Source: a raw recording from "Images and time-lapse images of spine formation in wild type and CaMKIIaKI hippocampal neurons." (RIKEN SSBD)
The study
The authors ask how CaMKIIalpha kinase activity and the small GTPase Rap1 regulate dendritic spines of mouse hippocampal neurons. Six movies follow the Rap1 activity sensor Raichu-Rap1 in dissociated neurons, three sessions with the CaMKII inhibitor KN93 and three with its inactive analogue KN92.

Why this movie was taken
It is one of the three KN93 sessions, to be compared with the KN92 controls. Neurons (16-21 days in vitro, 37 C) received KN93 30 min before imaging (10 uM, inferred); no stimulus during the movie is recorded. Colour is the background-subtracted YFP/CFP ratio in stepped pseudocolour, inferred order dark blue (low Rap1 activity), light blue, cyan, green, yellow, orange, red, magenta, white (high). There is no colour bar; the numeric range, and whether movies share it, is unknown. Black is outside a CFP threshold mask, so thin or dim processes may seem to break or vanish, and edge ratios are noisy. Single confocal view, 9 frames, 30 min apart (0 to 4 h, no printed clock), 0.0932 um per pixel (about 48 um across). Any projection or alignment is unrecorded.

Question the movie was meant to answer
With CaMKII inhibited, do Rap1 activity and the shape or number of dendritic spines change over hours, and if so, where and when?

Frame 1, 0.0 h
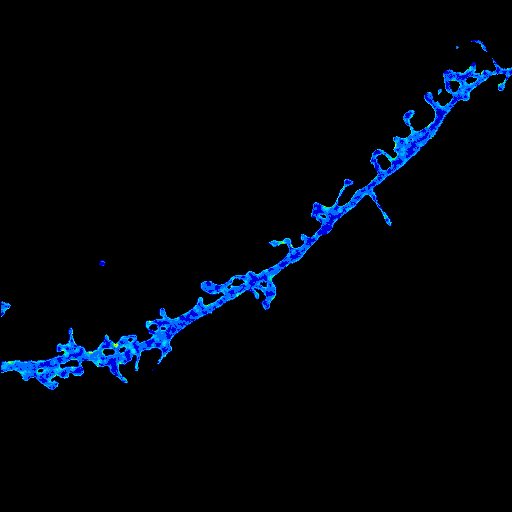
A stretch of hippocampal dendrite carries dozens of protrusions, many of them probably spines, the actin-rich compartments that receive most excitatory synapses. In other work, calcium entering through NMDA receptors activates CaMKII, which supports spine growth and regulates proteins such as SynGAP that inactivate Rap1; active Rap1 is often linked to thinner spines and AMPA receptor removal. Raichu-Rap1 reports the balance between activating exchange factors and inactivating GAPs, because Rap1-GTP binding within the sensor raises YFP/CFP. KN93 blocks calmodulin's activation of CaMKII but largely spares already autonomous kinase, so the test is whether losing ongoing activation shifts Rap1 activity and spine structure.

The dendrite starts with sensor readings near the bottom of the scale in both shaft and most protrusions, so no strong Rap1 compartment is apparent; scattered higher values hug edges, where the ratio is noisy. Its protrusions include short stubs, bulbous-headed spines and slender filopodium-like ones, the longest about 3.5 µm. Loops probably arise where neighbouring protrusions touch or overlap, making spine counts there uncertain. The neuron has already had KN93 for 30 min, so this is a reference point rather than an untreated baseline, and the low readings cannot yet be attributed to the drug.

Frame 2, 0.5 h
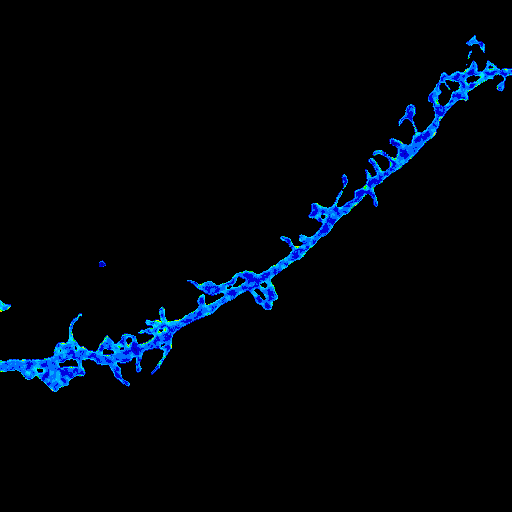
The dendrite is remodelling its protrusions in both directions while its Rap1 readings stay low. Below the shaft, the longest filopodium-like process has shortened from about 3.5 to 1.5 µm. Near the opposite end of the field, a thin process has lengthened, and one bulbous head has put out a slender tip. Another headed spine has gained a side branch beneath its head. One loop has opened into separate finger-like protrusions, supporting the idea that it was neighbours touching, while a headed spine farther along now seems joined to the adjacent loop.

Actin assembly at tips, opposed by disassembly and myosin pulling, probably drives these changes, which need no large shift in Rap1 activity, though 30 min sampling could miss brief pulses. Some thin processes may instead have tilted out of the confocal plane. Gains and losses are mixed, and hippocampal protrusions are motile without inhibitor, so this turnover cannot yet be credited to CaMKII block.

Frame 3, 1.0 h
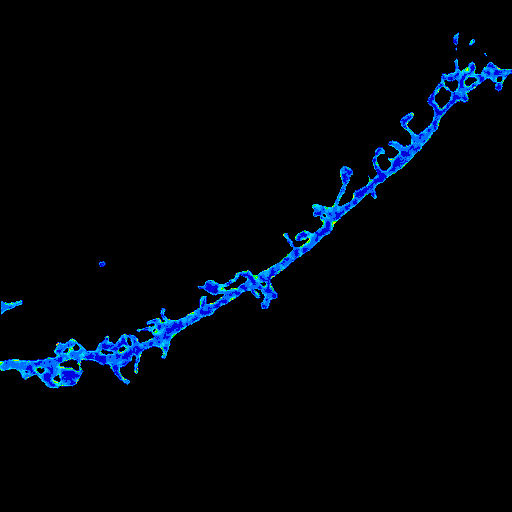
The dendrite keeps remodelling protrusion by protrusion, with thin ones mostly withdrawing while one headed spine enlarges. The long-necked spine midway along the shaft roughly doubles its head width, to about 1 µm, and its neck thickens. If it has not simply moved into focus, branched actin has probably expanded its head, so growth remains possible in KN93, perhaps through residual CaMKII activity or other Rho-family routes. Near it, one finger shrinks to a stub while its neighbour lengthens and curls into a headed hook. The spine that had grown a side branch loses it and bends into a hook.

Toward the opposite end, the long upper filopodium disappears, the slender process below the shaft falls from about 3 to 1 µm, and the bulbous head retracts most of its slender tip, as expected of exploratory extensions that are not stabilised. Rap1 readings stay low even in the enlarged head, so no sustained Rap1 shift accompanies these opposite outcomes.

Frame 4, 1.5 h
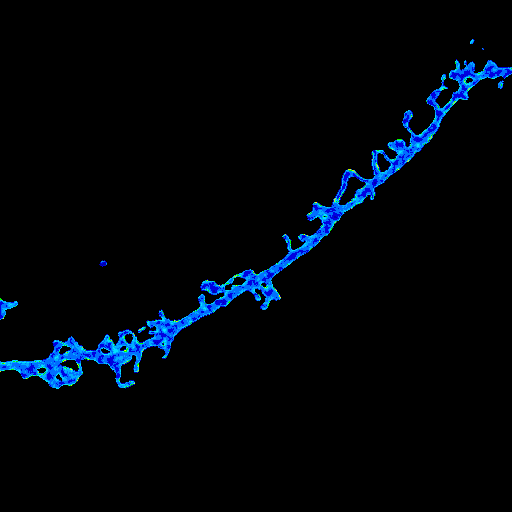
The dendrite's protrusions are changing form rather than simply growing or shrinking. The spine whose head had enlarged loses it, and a thin process about 2 µm long now runs from its bent tip back to the shaft, near where a small stub stood. That head was therefore not a stable enlargement, weakening my earlier suggestion of spine growth. Its volume may have fed the new process, or the stub may have extended to meet it. The neighbouring hook similarly straightens and closes a loop with the shaft. These are probably contacts or overlaps rather than membrane fusion, since the wide loop farther along has opened to leave a curved protrusion with a thin tip.

Between them, a finger broadens into a blunt head, and at the opposite end a process below the shaft turns its tip sideways. Such exploration implies active actin assembly despite KN93. Rap1 readings remain low in shaft and remodelled protrusions; the slightly higher values on thin bridges are within edge noise.

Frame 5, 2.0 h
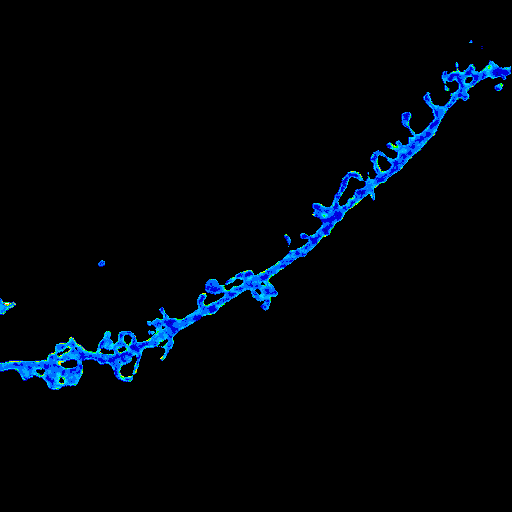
The dendrite is undoing some of its new bridges while forming others, as expected if protrusions touch and part without fusing, but its large movements have become rarer: the area gained or lost well away from the previous outline is about a fifth of that in either half hour of the first hour. The thin process joining the bent spine to the shaft now stops about 0.2 µm short of a tiny stub, leaving a hook. That gap is near the resolution limit, so the contact may have parted or a link too thin for the mask may persist. The neighbouring loop survives and rounds out. At the opposite end, the process that had turned sideways now meets its neighbour below the shaft, closing a new loop.

The blunt head formed earlier splits into two short fingers, so it too was not a stable enlargement. Farther along, the curved protrusion loses its outer part and narrows, while the nearby long-necked spine keeps a broad head. Local actin turnover probably drives these separate fates, with fewer long, exploratory processes now in play.

Rap1 readings stay low overall. Slightly higher patches in the new notch between the split fingers and beside a gap in a protrusion cluster could be local activation, but they border mask edges, where the ratio is noisy, and need to persist to count.

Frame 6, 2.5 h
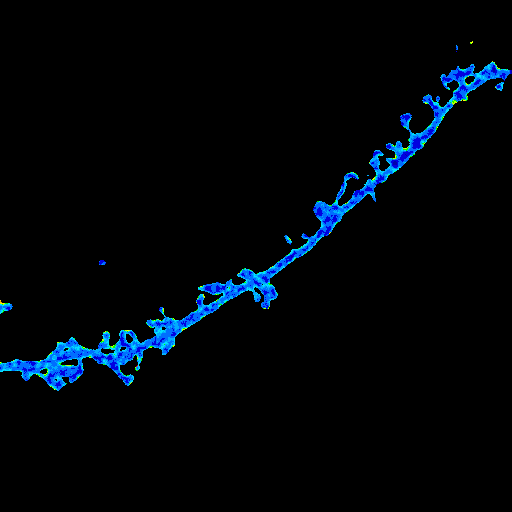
The dendrite lets go of several contacts at once, and the number of gaps enclosed by its protrusions falls from 15 to 8, so its loops look like neighbours touching rather than fused membrane. The loop closed half an hour ago below the shaft parts into a longer process with a widened tip and a shorter thin one. The rounded loop near mid-shaft opens into a knobbly protrusion and a separate stub, and a lattice of protrusions below the shaft separates into two fingers.

Individual protrusions also change shape. A round-headed spine stretches into a pointed spindle, a hooked process shrinks to a broad stub, and the forked protrusion at the base of the long hook fills into one rounded head. The two short fingers farther along stay separate, so the split of that blunt head has lasted half an hour. The long hook's stalk thins, and a small stub appears beside the curved protrusion. Local actin assembly and contraction probably still reshape spines in KN93, with some focus shift possible.

The higher Rap1 patches by the fingers and in the protrusion cluster have largely faded, so they were noise or brief activation. Rap1 readings otherwise stay low.

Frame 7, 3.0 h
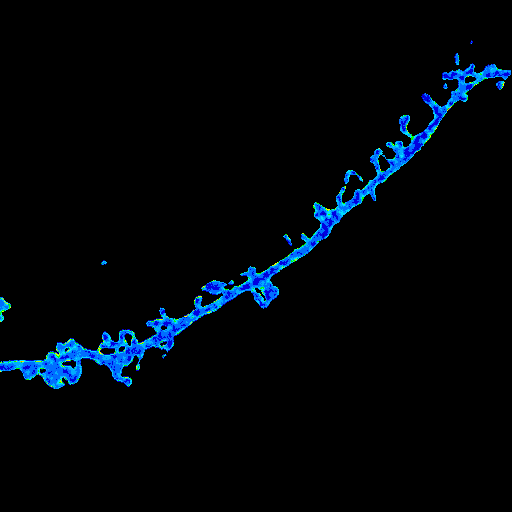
The dendrite is remaking contacts it released half an hour ago, so the same neighbouring protrusions appear to meet and part repeatedly. The two fingers below the mid-shaft rejoin at their tips around a narrow slit, and a thin bridge again links the knobbly protrusion to its neighbour. Touching or overlapping membranes explain this reversal better than fusion.

Other spines change outline. The rounded head at the base of the long hook becomes angular with a pointed corner, and the broad protrusion opposite the two fingers narrows to a stub with a slender side branch. Farther along, a round-headed spine curls into a hook, while its neighbour loses a small side stub. Actin probably continues to push and withdraw small patches of membrane despite KN93. The long hook's thinned stalk now shows a gap, but its outer part stays in place, so a connection too thin or dim for the mask is likelier than severing.

Rap1 readings remain low on the scale, with no sustained spine-specific rise, but they have crept up along the whole dendrite: about a fifth of its interior now reads above the two commonest low steps, against an eighth at the start. So small and uniform a change may be sensor or background drift as easily as Rap1 activation.

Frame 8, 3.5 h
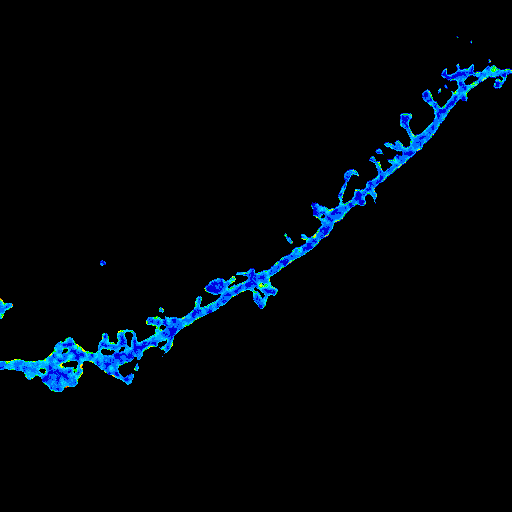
The dendrite keeps reshaping its spines without any lasting direction, while its Rap1 readings drift slightly upward as a whole. The spine that had curled into a hook now carries a broad, blunt head on a straight neck, and the spine next to it, toward the upper end, rounds its head. Actin rearrangement could restore a head without new spine formation, although rotation or refocusing could also reveal it.

Contacts reverse again. The two fingers below mid-shaft splay apart at their tips, the knobbly protrusion loses its bridge and thins, and a loop lower along the shaft opens into a finger. The spindle becomes rounder and gains a short side arm where an isolated speck lay. The long hook's stalk is continuous again while its tip shortens, supporting a masked connection rather than severing.

Rap1 readings still sit low in the reshaped heads, but about a quarter of the dendrite's interior now reads above the two commonest low steps, twice the starting share. Mild net Rap1 activation would do this; so would unequal bleaching of the two fluorophores. Small higher patches at the splayed fingers' base and in the upper-end shaft could be local activation, but a single frame cannot distinguish that from noise.

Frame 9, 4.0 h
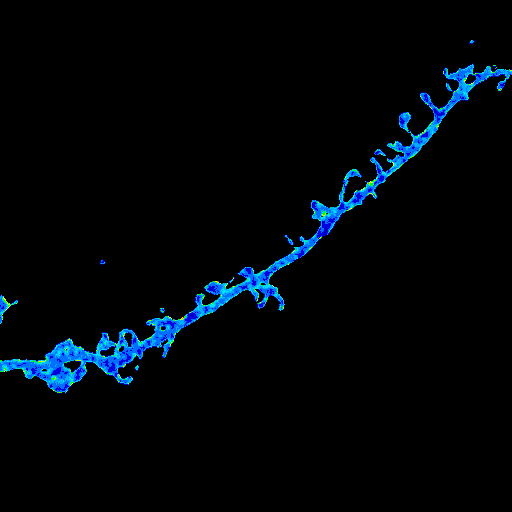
The dendrite ends the session still remodelling its spines, with Rap1 readings low on the scale but slightly above where they began. Below mid-shaft, the two splayed fingers become three slender processes, one extending about 1.5 µm into a curved tip, so a broad protrusion has probably resolved into separate actin-driven extensions. Opposite them, the stub broadens into a head and loses its slender side branch. The spindle's new side arm breaks down to an isolated sliver, while the long hook evens out in width as its stalk thickens. Toward the upper end, a blunt spine head rounds up on a thinner neck.

The higher Rap1 patches at the fingers' base and upper-end shaft have faded; new ones beside the hook and in the neighbouring protrusion are equally small, probably noise or brief activation. Over 4 h, this dendrite shows turnover that slowed after the first hour, with no clear net gain or loss of spines. Its readings rose gradually in shaft and protrusions alike, by about 0.4 of a colour step, so any Rap1 activation is mild and not confined to spines. Sensor or background drift could produce the same rise, and attributing either result to CaMKII inhibition requires the KN92 controls.

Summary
Dendritic spines change shape through actin assembly and disassembly. CaMKII, Rap1 and other GTPases can influence that balance. Raichu-Rap1 reports the net result of exchange factors and GAPs, while KN93 blocks calmodulin's activation of CaMKII.

Under KN93, this dendrite remodelled most in the first hour, then more quietly: outline change per half hour fell to between a quarter and a fifth from 2.0 h on. A filopodium-like process below the shaft shortened from about 3.5 to 1.5 µm by 0.5 h, fell to a stub by 1.0 h and never regrew. A long-necked spine enlarged its head at 1.0 h, lost it by 1.5 h, then persisted as a hook. Its stalk seemed broken at 3.0 h and continuous at 3.5 h, suggesting a thin connection below the mask. Neighbouring protrusions repeatedly closed and opened loops, with several parting at 2.5 h, probably by touching or overlapping. Slender processes still extended at 4.0 h. Meanwhile Rap1 readings stayed low on the scale but crept up together in shaft and protrusions, by about 0.4 of a colour step. Local actin turnover probably drove the shape changes, with some contribution from focus or tilt.

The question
Partly answered. Protrusion shape changed in every interval, in both directions and along the whole dendrite; the long-necked spine (0.0, 1.0, 2.0, 3.0 and 4.0 h) shows this best. Protrusion number showed no clear net trend between 0.0 and 4.0 h, but overlaps and masking prevent a firm count. Rap1 readings rose gradually and everywhere, clearest by 3.5 and 4.0 h; no spine held a lasting local rise, and most higher patches bordered gaps or edges. The companion sessions do not tie these changes to CaMKII inhibition. One KN92 dendrite rose more than twice as much over 4 h, another fell slightly over 3 h, and the other two KN93 dendrites stayed flat. Outline turnover under KN92 also overlapped that under KN93, and one KN92 session slowed too. Bleaching or background drift could explain the rise. With so few dendrites, a first frame already 30 min into KN93, and 30 min sampling, a modest effect or a brief pulse could be missed.

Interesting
1. Some loops endure. One near the upper end encloses a gap 0.5 to 0.9 µm across in all nine frames, while others open. Its protrusions may embrace an unlabelled bouton or axon. Confidence is low; presynaptic labelling with super-resolution or electron microscopy would test this.

2. The protrusion cluster near the lower end becomes about a quarter larger in area between 0.0 and 4.0 h, much of it by 0.5 h, and an upright thin process that had lengthened at 0.5 h is gone by 1.0 h. Spines may be merging into sheet-like, branched-actin extensions, or simply overlapping. Confidence in the outline change is moderate, in the mechanism low; z-stacks with a membrane marker and F-actin probe, plus Arp2/3 inhibition, would help.

3. At 4.0 h, two small higher-ratio patches, in the protrusion at the long hook's base and in the lower-end cluster, lie near gaps seen at 1.0 h. They may mark Rap1 activation where membranes meet, but dim pixels in newly filled gaps are likelier. Confidence in activation is low; faster imaging with a Rap1-binding-dead sensor would separate these.

